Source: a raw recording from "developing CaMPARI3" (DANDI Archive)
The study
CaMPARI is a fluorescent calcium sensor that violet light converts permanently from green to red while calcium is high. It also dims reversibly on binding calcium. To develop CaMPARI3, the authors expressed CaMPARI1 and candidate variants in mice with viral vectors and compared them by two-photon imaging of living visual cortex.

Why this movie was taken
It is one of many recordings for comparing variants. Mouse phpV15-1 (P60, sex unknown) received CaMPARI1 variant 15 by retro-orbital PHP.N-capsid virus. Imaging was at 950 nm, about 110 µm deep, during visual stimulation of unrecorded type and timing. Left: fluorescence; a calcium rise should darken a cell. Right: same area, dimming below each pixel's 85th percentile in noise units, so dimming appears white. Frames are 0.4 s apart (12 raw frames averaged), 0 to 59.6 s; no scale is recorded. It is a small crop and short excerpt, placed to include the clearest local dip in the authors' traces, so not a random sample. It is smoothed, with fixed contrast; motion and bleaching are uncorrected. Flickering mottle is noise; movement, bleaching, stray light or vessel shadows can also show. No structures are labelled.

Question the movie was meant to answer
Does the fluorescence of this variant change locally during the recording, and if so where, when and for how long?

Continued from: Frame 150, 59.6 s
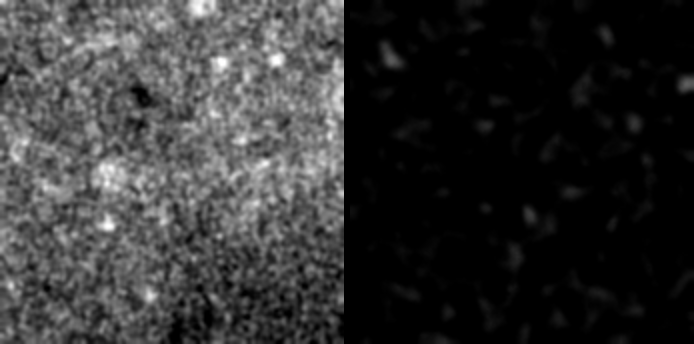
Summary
Neurons in upper visual cortex carry CaMPARI1 variant 15. Spikes or synaptic input should raise calcium, which binds the sensor's calmodulin and dims the chromophore; as pumps and exchangers clear the calcium, brightness returns. A presumed soma, several small process profiles and a large bright structure cut off by the field's border stand out from diffusely labelled neuropil.

The soma dimmed locally near 21.6, 28.0 and 36.0 s, for roughly 2 s each, and more shallowly from about 53 to 57 s; a dip at 14.8 s is weak. The 28.0 s dip was deepest, removing nearly all the soma's signal above neuropil. The border structure dimmed near 24, 35, 43 and most strongly 55 to 56.4 s. The neuropil dimmed broadly many times, including near 2.4, 10, 24, 32.8, 43.2 and, most strongly, 54.8 s. Small profiles and the dark gap kept their positions, drifting sideways by less than a raw pixel, and flickered about as much as unlabelled tissue.

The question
Mostly answered. Fluorescence did change locally, in two places. The presumed soma left of centre dimmed at about 20.8 to 22.8 s and 27.2 to 29.2 s, far more than grain produces anywhere else. Smaller dips came at 35.6 to 36.8 s and 52.8 to 57 s. The structure at the right border lost about three quarters of its signal by 55.2 to 56.4 s and had only partly recovered by the end. Both dimmed in place while neighbours held still, so calcium is likelier than displacement. It is not proven: a depth shift could spare vertical processes, the border structure is cut off, and its dips coincide with broad dimming. Most of the 28 s dip reversed within about 1.2 s, quicker than purified CaMPARI1 releases calcium (0.29 per second [PMC6202339]), so this variant's kinetics would need checking. Stimulus timing is unknown, and one clip cannot rank the variant.

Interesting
1. The soma's two large dips are brief and deep, while the one from 53 s is shallow and lasts about 4 s. Short bursts against a longer train of spikes would explain the difference, or different stimuli. Confidence is low to moderate. Aligning repeated trials to stimulus and running records, with electrical recording from the cell, would test it.

2. Broad neuropil dimming recurs at irregular intervals of about 2 to 12 s, and the local dips tend to coincide with it. Neuropil in mouse visual cortex is visually driven and coherent over distance [PMC5519560], so shared synaptic input is possible. Blood absorption is a real rival: calcium-insensitive GFP also changes during visual stimulation under two-photon imaging [PMC12119086]. A calcium-insensitive second fluorophore and a vessel dye would separate these.

3. The border structure stayed dim for about 2 s after the neuropil recovered near 44 s, so it is not simply following the shared dimming. It may be a second active soma. Confidence is moderate. Imaging a wider field around it, with fast volume scanning to catch depth shifts, would show its shape and settle displacement.

